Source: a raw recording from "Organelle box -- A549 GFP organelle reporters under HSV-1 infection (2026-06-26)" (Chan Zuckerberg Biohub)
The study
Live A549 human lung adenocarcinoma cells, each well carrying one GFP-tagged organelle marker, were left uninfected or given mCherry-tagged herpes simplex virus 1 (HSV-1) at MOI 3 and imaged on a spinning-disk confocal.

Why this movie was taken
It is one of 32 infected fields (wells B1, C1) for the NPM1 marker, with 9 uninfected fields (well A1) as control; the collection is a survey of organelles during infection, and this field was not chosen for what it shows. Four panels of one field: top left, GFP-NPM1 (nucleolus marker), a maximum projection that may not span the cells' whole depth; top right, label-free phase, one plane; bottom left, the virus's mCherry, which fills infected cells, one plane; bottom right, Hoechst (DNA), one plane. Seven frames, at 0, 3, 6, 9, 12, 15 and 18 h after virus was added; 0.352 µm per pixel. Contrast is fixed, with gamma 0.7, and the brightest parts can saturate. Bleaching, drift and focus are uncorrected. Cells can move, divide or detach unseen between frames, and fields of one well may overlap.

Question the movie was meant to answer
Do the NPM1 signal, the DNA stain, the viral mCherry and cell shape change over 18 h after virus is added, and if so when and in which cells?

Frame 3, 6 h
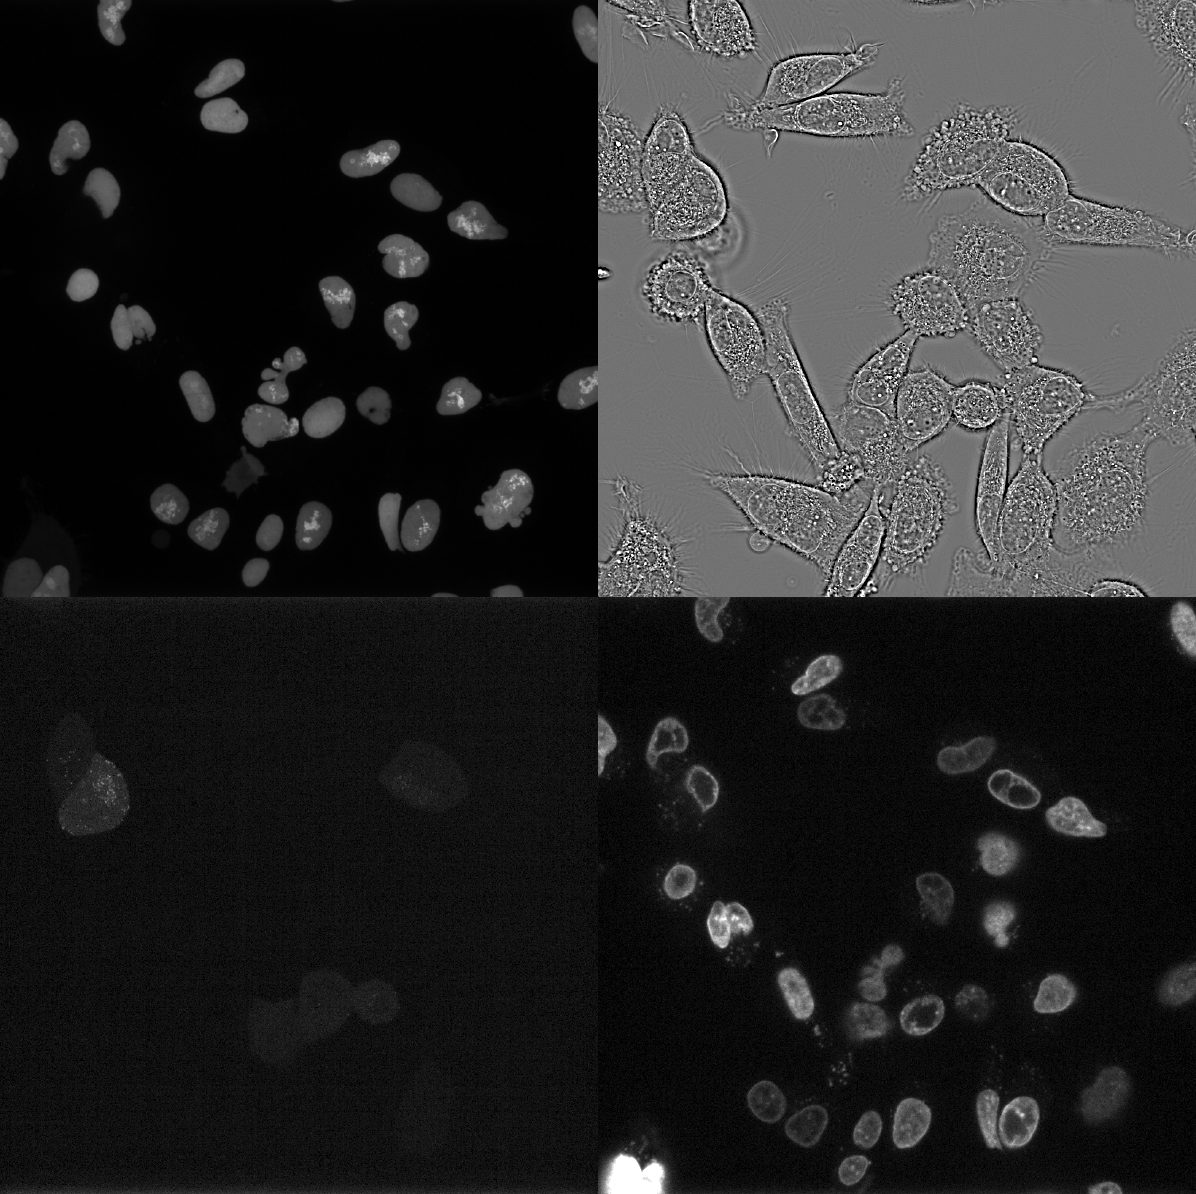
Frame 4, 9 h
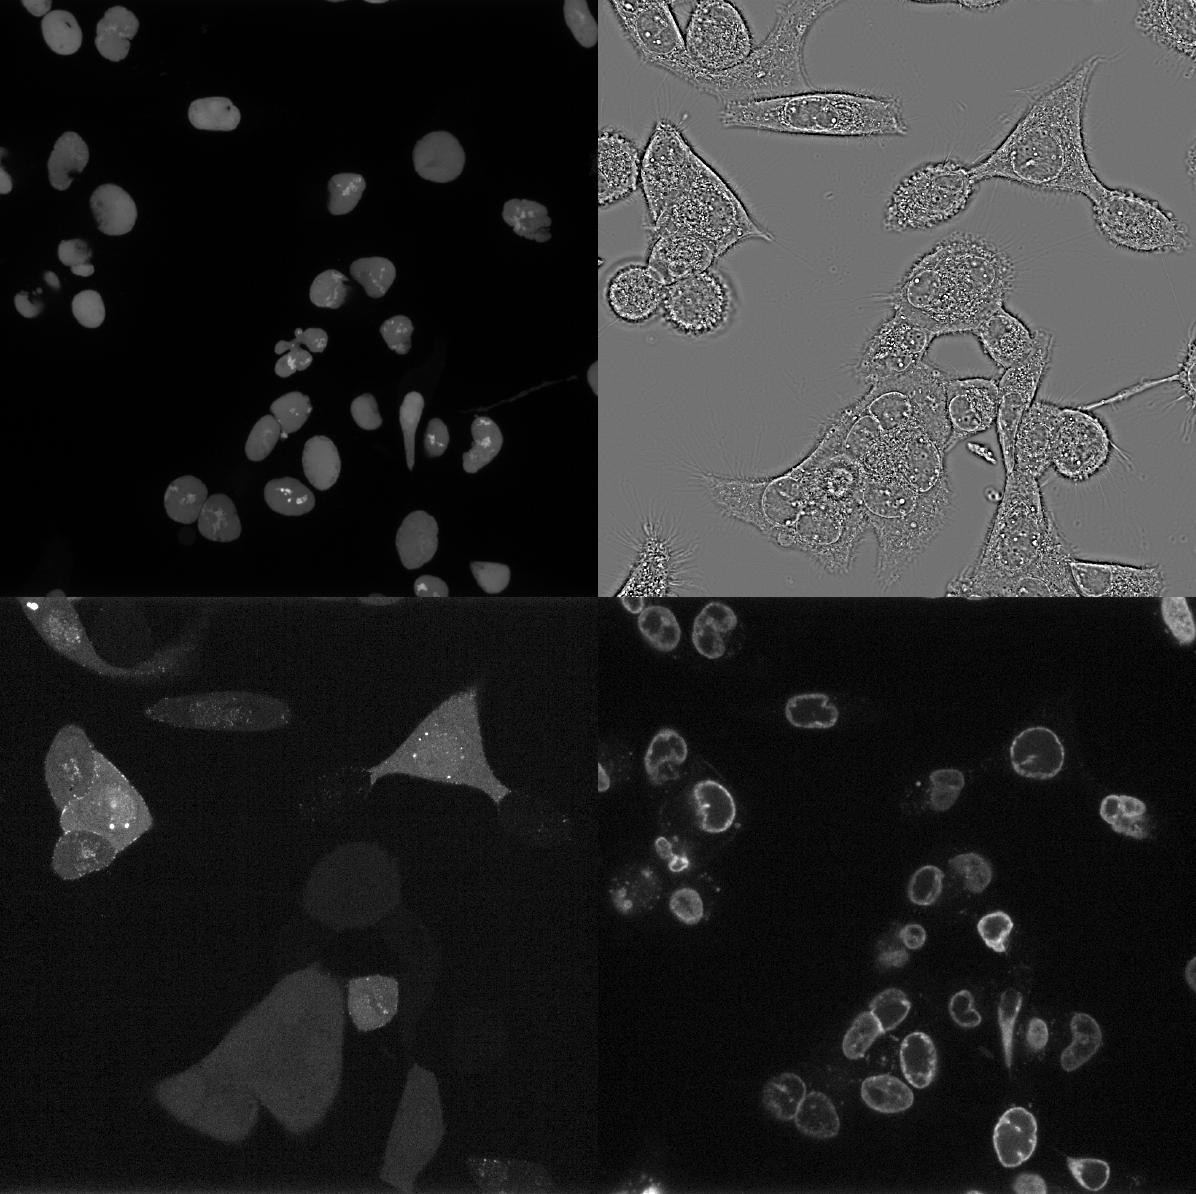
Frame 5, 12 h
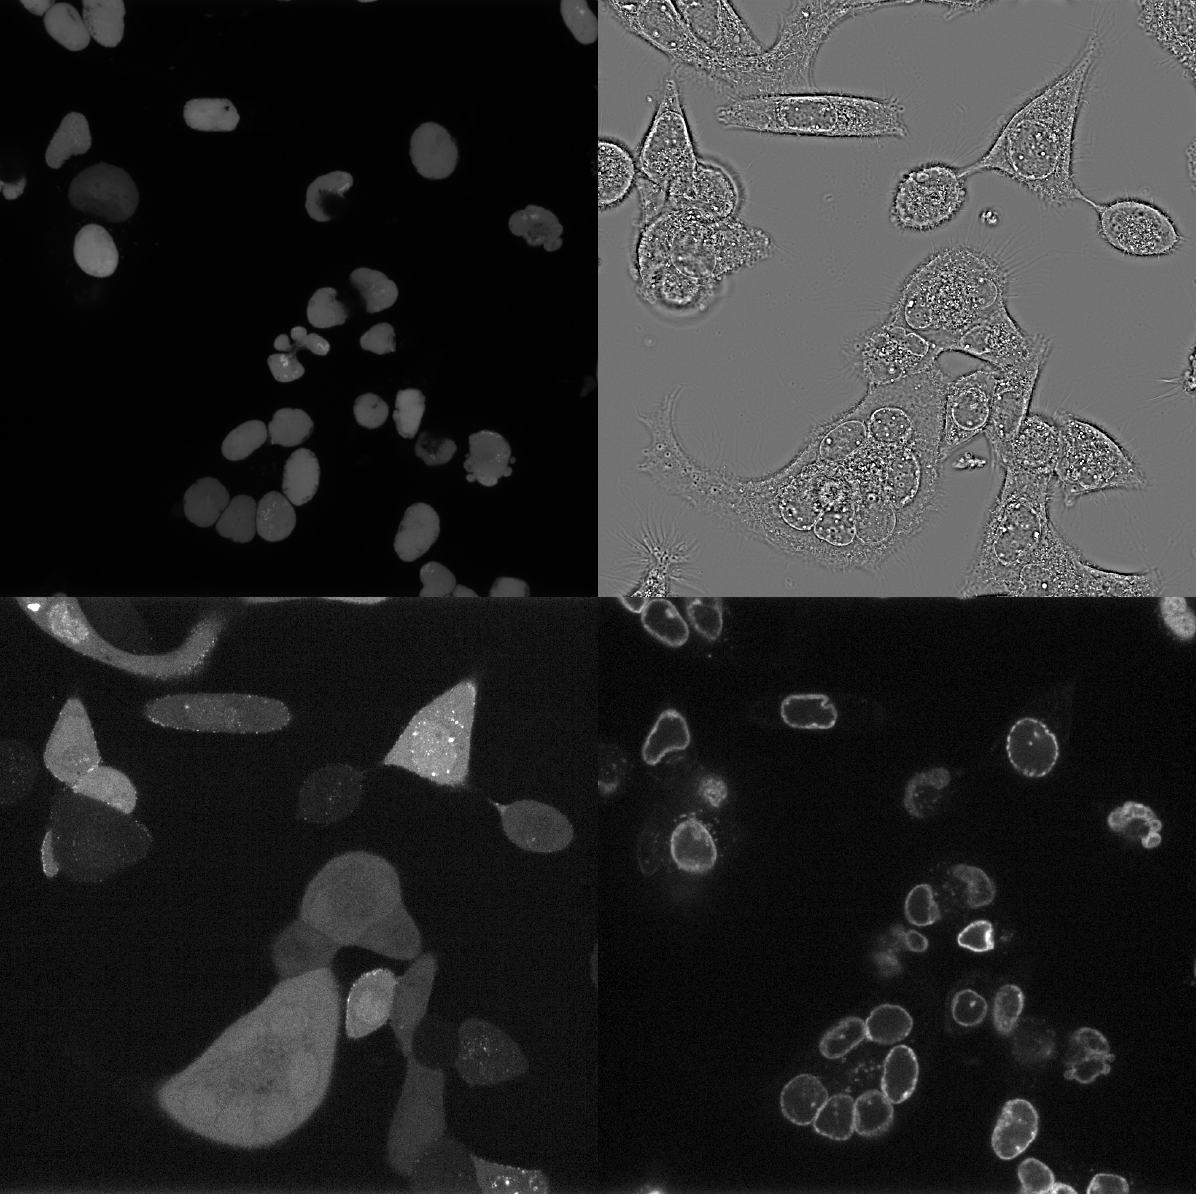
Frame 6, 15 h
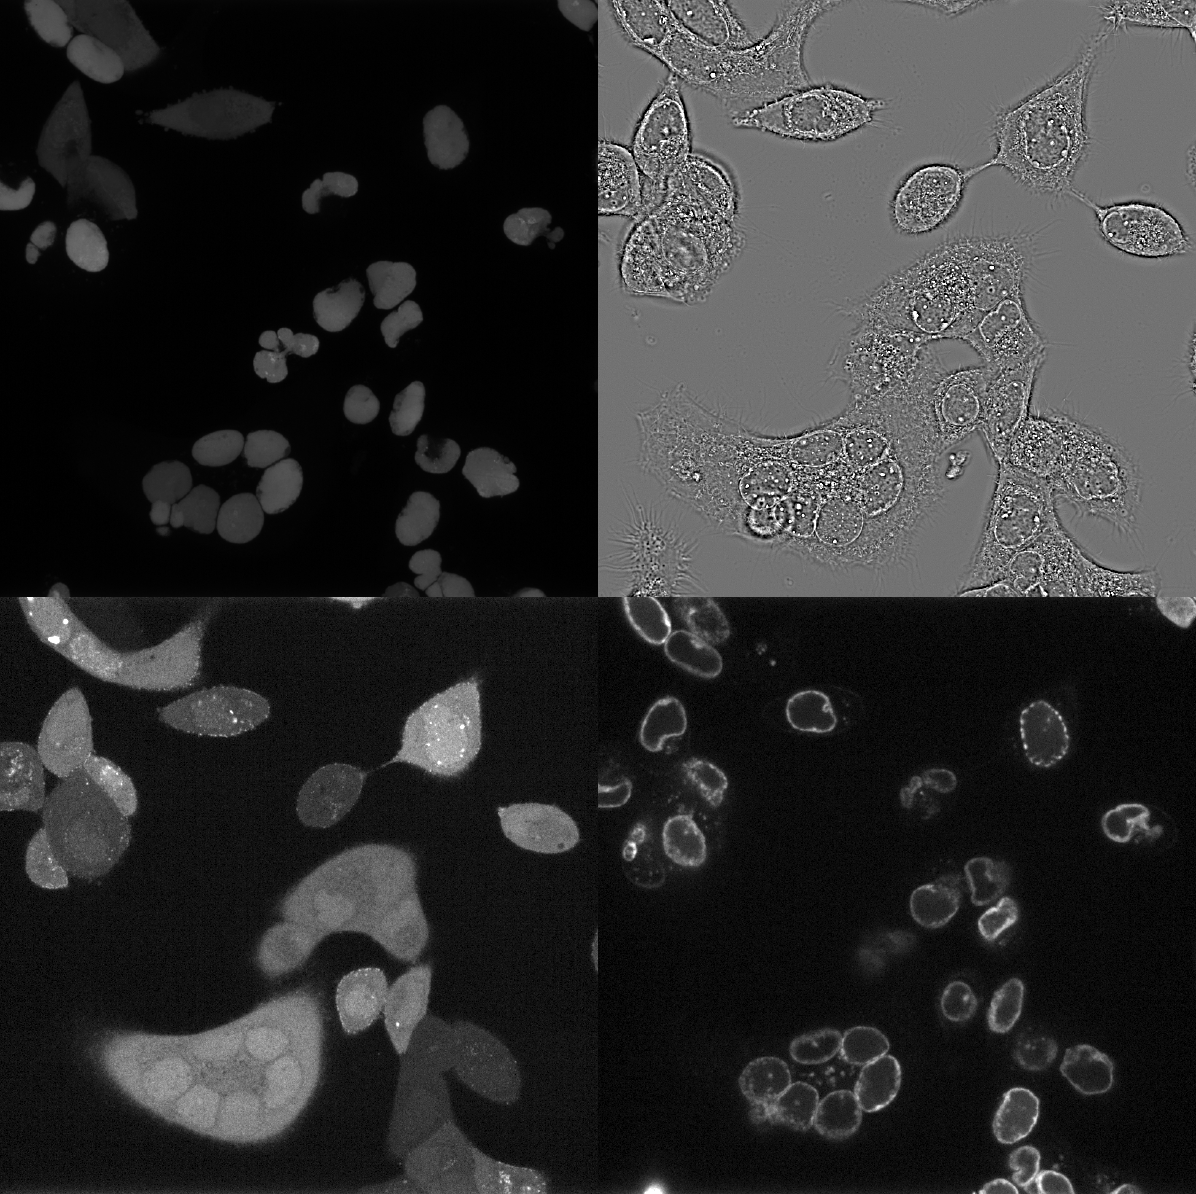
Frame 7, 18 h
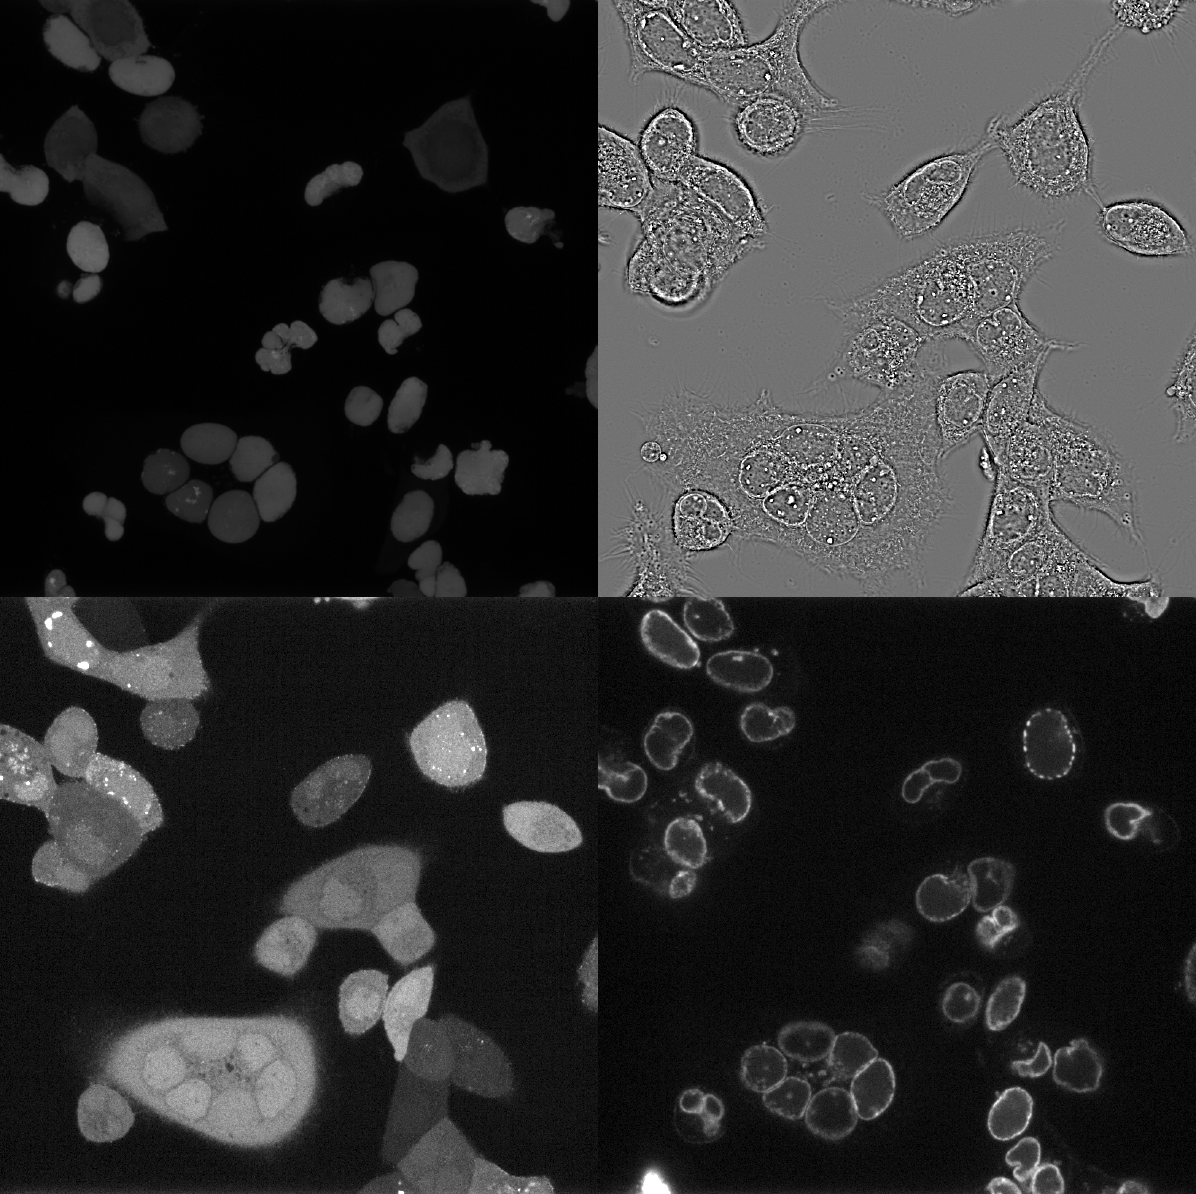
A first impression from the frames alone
NPM1 leaves the nucleus cell by cell while chromatin stays in place, and mCherry level does not predict which cell goes next. Seen: in a few cells, nuclear NPM1 drops several-fold within one interval and then fills the cell, while the Hoechst rim persists. In the triangular cell summed NPM1 is nearly conserved, so the protein redistributed rather than being destroyed. The weakly labelled upper-edge cell had over tenfold less mCherry than the triangular cell, yet lost retention first. Known: HSV-1 remodels the lamina, and dilated nuclear pores have been reported. Inference: an abrupt permeability change, by rupture, dilated pores or failed import, that is set by something other than reporter load.

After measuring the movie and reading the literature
Some infected nuclei spill NPM1 late
By 18 h of herpes simplex infection, 23 of 140 scored infected nuclei in four fields had lost much of a nucleolar protein to the cytoplasm while their DNA was mostly still in place; the virus signal at 18 h does not tell which, though an early signal weakly does.

Untested first: nothing here separates envelope rupture, dilated pores, failed import, export or late cell death. That needs an inert nuclear reporter, a lamin or pore marker, a viability marker, z-stacks and shorter intervals.

What is seen is solid. Infected nucleoli first fade into the nucleoplasm. Then, in a minority, the nuclear NPM1 pool spreads through the cell. The triangular cell goes from nucleus 111 and cytoplasm 1.4 at 15 h to 36 and 44 at 18 h, with its Hoechst rim still in place. The weak upper-edge cell had already lost retention at 15 h, with mCherry about 21 times lower. A brighter six-nucleus syncytium kept its NPM1 throughout.

Across the four infected fields opened, 23 of 140 scored nuclei had escaped wholly or partly by 18 h, 110 had not, and seven were ambiguous. All four fields and both wells contribute. In two uninfected fields, from one well, cytoplasmic NPM1 was seen only with mitotic or newly divided chromatin.

The claim about mCherry needs narrowing. Level at 18 h carries no information (AUC 0.55). Level at 12 h does when pooled (AUC 0.74, within-field p 0.005; 0, 9 and 10 of 28 escaped by tertile), and 16 of 40 nuclei positive at 9 h escaped against 1 of 29 not yet positive. But B_1_2 shows no such association or the reverse, none of four nuclei with onset by 6 h escaped, and only 84 of 133 could be tracked, leaving out the weak cell itself. Early expression is therefore a weak, provisional predictor.

'Abrupt' is not established: five of 14 newly affected nuclei at 18 h were only partly emptied, mostly in one field, and one nucleus of the 14 was partial at 15 h and equalised by 18 h. In one cell, nuclei in an apparently shared cytoplasm differed; but the lagging nucleus was also falling, nuclei in two other cells looked alike, and the main syncytium retained as a unit. I do not claim a nucleus-level switch.

The GFP image is a maximum projection and mCherry a single plane. Projection could distort sums, partial ratios and the slight depletion of NPM1 in escaped nuclei (0.93 against 1.16 for mCherry). It could not make nuclear signal fall while cytoplasm brightens.

The nearest work opened reports dilated pores and envelope damage late in HSV-1 infection by electron microscopy (PMC6584977); viral redistribution of NPM1 via UL24 is also reported (PMC3019417). What remains new, within what I searched, is watching NPM1 leave individual nuclei in live cells. The record has no paper. It is a new case of a known kind.

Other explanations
1. Import failure or active export with an intact envelope, about 35%. For: fully escaped nuclei hold slightly less NPM1 than cytoplasm (median N/C 0.93) while mCherry does not (1.16); GFP lower in 12 of 14 after removing one bad ring. Caveat: GFP is a projection, mCherry one plane. Against: the single discordant multinucleate cell, itself explicable by lag.
2. Late cell death with general permeability, about 15%. Against: mCherry retained, intact phase outline. No viability marker, so untested.
3. Mitosis: explains all interphase-like exceptions in controls checked and some weakly infected cells with clumped chromatin that I excluded (B_1_2 near 143,485; C_1_10 near 108,397). Under 10% for rim-chromatin cells; cells labelled escaped with out-of-plane DNA are less certain.
4. Projection overlap: rejected for the named cells because nuclear signal itself falls; may affect some partial N/C values.
5. Escape unrelated to infection stage: still open, since B_1_2 shows no association.

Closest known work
NEAREST: PMC6584977 (opened). Wild 2019, HSV-1 in Vero cells; EM shows pores dilated up to 400 nm and nuclear material protruding at 12-16 h, aided by Us3; cites envelope breakdown in HSV-1-infected mouse fibroblasts. Same: late barrier damage. Left as new: a named host protein followed from nucleus to cytoplasm in single live cells.
PMC3019417 (opened). HSV-1 redistributes B23/NPM1, UL24 involved. Same: protein and virus. Differs: an abstract without a live cell-by-cell time course; the passages read do not mention transfer to the cytoplasm.
PMC4704560 (opened). NPM1 binds HSV-1 US11; no such time course in the passages read.
PMC13506004 (opened). Early, entry-driven nuclear DNA blebbing through envelope breaks at about 3 h; differs in time and cargo.
PMC12204162 (opened). HSV-1 aggregates of ribosome-biogenesis factors; the terms searched found no NPM1 passage.
PMC9773396 (not opened; abstract). Parvovirus, raised late envelope permeability.

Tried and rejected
The first automatic nuclear/cytoplasmic score was contaminated by neighbouring nuclei outside the Hoechst plane; replaced by masked rings and checked crops. Nuclear area and NPM1 level at 6-9 h did not predict escape (pooled AUC 0.45-0.58). The syncytium mask at 9 h covered nearly the whole image and was discarded; syncytium areas at other times are approximate. Rings for two overlapping cells (B1_4 tapered; C1_14 506,140) caught neighbours. In my first version I called all 14 nuclei intact at 15 h, estimated a one-hour transit and gave 13 of 15 for NPM1 against mCherry; these are withdrawn or corrected here.

